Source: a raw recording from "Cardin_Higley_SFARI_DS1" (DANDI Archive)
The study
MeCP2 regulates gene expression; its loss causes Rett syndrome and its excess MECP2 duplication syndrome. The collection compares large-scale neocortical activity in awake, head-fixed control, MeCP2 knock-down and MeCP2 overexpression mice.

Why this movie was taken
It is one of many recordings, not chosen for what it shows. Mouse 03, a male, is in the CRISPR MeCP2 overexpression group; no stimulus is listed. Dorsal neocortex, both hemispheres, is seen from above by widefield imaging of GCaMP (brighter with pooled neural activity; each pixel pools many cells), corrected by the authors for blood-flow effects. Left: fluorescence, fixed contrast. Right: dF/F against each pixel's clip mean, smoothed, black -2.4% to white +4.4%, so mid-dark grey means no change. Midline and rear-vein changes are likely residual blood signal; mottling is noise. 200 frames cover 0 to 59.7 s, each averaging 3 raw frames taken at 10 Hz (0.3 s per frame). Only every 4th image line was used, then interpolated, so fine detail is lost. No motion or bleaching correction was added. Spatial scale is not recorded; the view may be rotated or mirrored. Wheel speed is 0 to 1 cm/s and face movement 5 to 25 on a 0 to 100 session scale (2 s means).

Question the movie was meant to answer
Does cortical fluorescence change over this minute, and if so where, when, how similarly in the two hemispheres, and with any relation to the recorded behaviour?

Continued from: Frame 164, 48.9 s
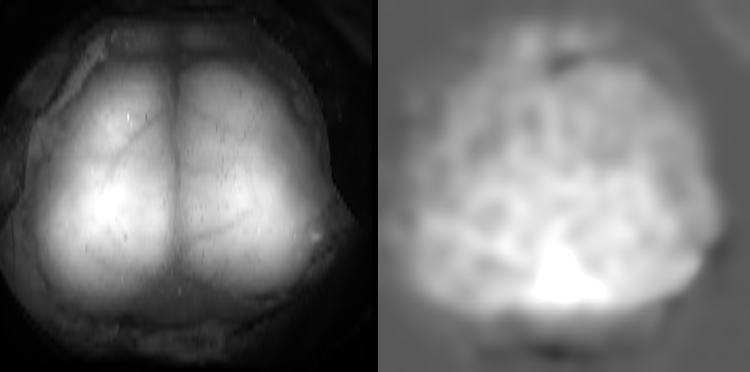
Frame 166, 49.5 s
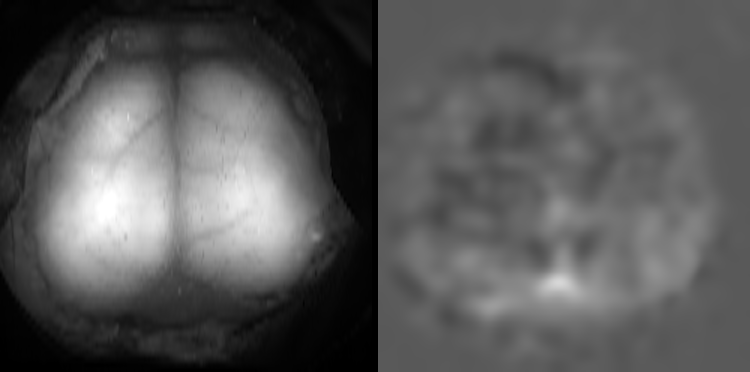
Neurons across most of the dorsal cortex probably stopped firing together soon after the broad burst, and the decline was uneven. By 49.2 s mean fluorescence had fallen to about 1.5% above the mean, with frontal cortex near 1% and middle cortex about 1.7 to 2.3%. Posterior cortex of one hemisphere, probably including visual areas, held about 2.5%, against 2% in the other. By 49.5 s most areas are at or slightly above the mean, with up to about 1% left posterolaterally, mainly in that hemisphere. Local firing may have outlasted the shared drive there, as it did in the same hemisphere at 7.5 s but in the opposite one at 21.3 s.

The height above the usual floor halved in about 0.5 s, so calcium clearance and GCaMP unbinding after brief firing can explain the fall. The dark band behind the cortex vanished during the first step; any displacement it marks is too small to have created the burst. The rear midline stays bright, with small dark flanks, after nearby cortex has dimmed, which supports a vascular source.

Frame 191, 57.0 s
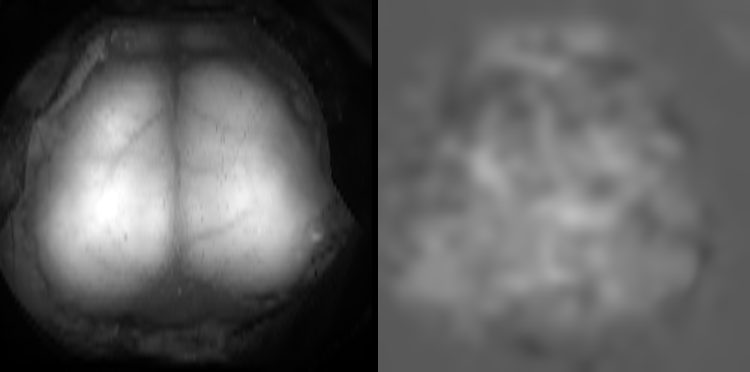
Neurons across the dorsal cortex went through several rises and lulls, ending with a sustained burst in middle cortex. At 50.1 to 50.4 s frontal and anterolateral cortex, probably motor, was up to about 0.8% high while middle cortex stayed about 0.5 to 1% low, another regional separation. Middle cortex then reached about 2% at 51.0 s, fell to about 1.5% low by 52.2 s, and jumped with posterior cortex to about 2% at 52.8 s. It was low again by 53.7 s, with frontal areas less affected, and a weaker rise of about 1% followed at 54.6 s.

Between 55.8 and 56.4 s two mirror-image patches, probably somatosensory or parietal, climbed to about 3%, starting in one hemisphere, and held through 56.7 s before easing to about 1 to 1.5% now. Face movement was among its highest values from 56 to 58 s and the wheel moved slightly, as during the paired patches at 10.8, 20.7 and 31.2 s. Small body movements and their sensory feedback are therefore a plausible source, although timing within each 2 s is unknown.

The rear midline flared at 50.7 and 55.8 s, just before the cortical peaks, and is probably vascular.

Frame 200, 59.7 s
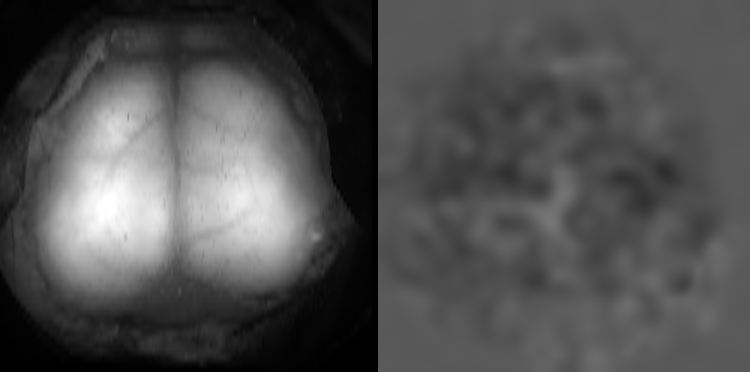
Neurons across most of the dorsal cortex probably fell quiet together in one of the deepest lows of the minute, then recovered briefly. By 57.6 s a roughly mirror-image middle territory, probably somatosensory or parietal, was about 1% low while frontal cortex stayed near its mean. The low eased at 57.9 s, then deepened to about 1.5 to 2% in middle and posterior cortex of both hemispheres by 58.5 to 58.8 s, with frontal areas about 1% low. Medial posterior cortex was near 1% high by 59.1 s and middle and posterior cortex about 0.5% at 59.4 s, but most areas are now slightly low.

This low began about 1 s after the sustained rise and was deepest in much the same middle territory. Local inhibition or synaptic depression after prolonged firing could therefore contribute, as could delayed blood volume, alongside withdrawal of shared excitation. The bright posterolateral edge at 58.8 s marks a displacement too small to produce a 2% drop. The midline strip stayed nearer its mean, perhaps vascular.

Over the minute, largely bilateral, irregular swings recurred, often posteriorly weighted. Cortical fluorescence tended to be higher in the 2 s periods with more face movement or slight wheel motion, though strong bursts also came without either.

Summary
GCaMP reports calcium entering active neurons, pooled across many cell bodies, dendrites and axons. During this minute, neurons across the dorsal cortex probably waxed and waned together, with about 20 rises. Brief bursts of about 2 to 4% favoured posterior and middle cortex of both hemispheres, as at 0.9, 6.9, 16.5, 28.5, 37.8, 43.2, 48.9 and 52.8 s; frontal cortex swung about half as much. Longer rises near 10.8, 20.7, 31 and 56.4 s centred on paired middle patches. The deepest lows, about 2% in middle cortex, came at 17.4 to 17.7, 22.8, 33.9 and 58.8 s. Intervals were irregular, without one dominant rhythm.

Shared thalamic or neuromodulatory drive, matched across the midline by callosal axons, could produce these swings, and its withdrawal the lows. Frontal cortex at times acted separately, most clearly at 8.7 s, so one uniform drive is not enough. The bursts fall by half in about 0.3 to 0.7 s, which brief firing and published GCaMP6 half-decays of 0.14 to 0.51 s can roughly explain (PMC4177405). Brain displacement is too small to create the swings, but residual blood signal may distort medial amplitudes.

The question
Largely answered. Fluorescence clearly changes, most strongly in middle and posterior cortex. Matching regions of the two hemispheres are closely correlated (about 0.9 to 0.98), with modest one-sided remnants at 7.5 and 49.2 s in one hemisphere and at 21.3 s in the other.

There is a relation to behaviour: 2 s periods with more face movement had higher cortical fluorescence (rank correlation about 0.47), strongest in middle and medial cortex, and four of the five periods with slight wheel motion contained the sustained paired patches. Fluorescence tended to be lower in the following 2 s. The link leans on a few periods in this minute, but another recording of the same mouse shows it more strongly (about 0.74). Large bursts at 6.9, 37.8 and 48.9 s came with low face movement and a still wheel, so movement does not explain all of them. Timing within 2 s, and so cause, is unknown. Residual blood signal can also follow movement: fluorescence from calcium-insensitive GFP changes at running onset in mice (PMC12119086). One animal without a matched control cannot reveal a MeCP2 effect.

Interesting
First, the minute may hold two kinds of event. Sustained rises, with mirror-image patches probably in somatosensory or parietal cortex, accompany small movements; brief posterior bursts often do not. In other mice, spontaneous whisking can accompany whole-body twitches that nudge the wheel (PMC13326863), so the patches may carry body feedback or movement signals. The pattern is fairly secure, the areas' identity less so. Frame-rate face and wheel traces with sensory mapping would test it.

Second, frontal cortex sometimes rose while middle cortex stayed flat or low (6.0, 8.7, 36.6 and 50.4 s), alike on both sides, so motor areas probably receive partly separate drive. It did not consistently lead the bursts: regions rose together within the sampling limit. Faster imaging and paired electrodes would show any order.

Third, the brief bursts are unlike the epileptiform events of some GCaMP6 mouse lines, which exceed 10% and usually spare visual cortex (PMC5604087); these reach about 4% or slightly more and include probable visual areas. Whether MeCP2 excess changes their size or rate needs many control and overexpression mice, compared at matched movement.

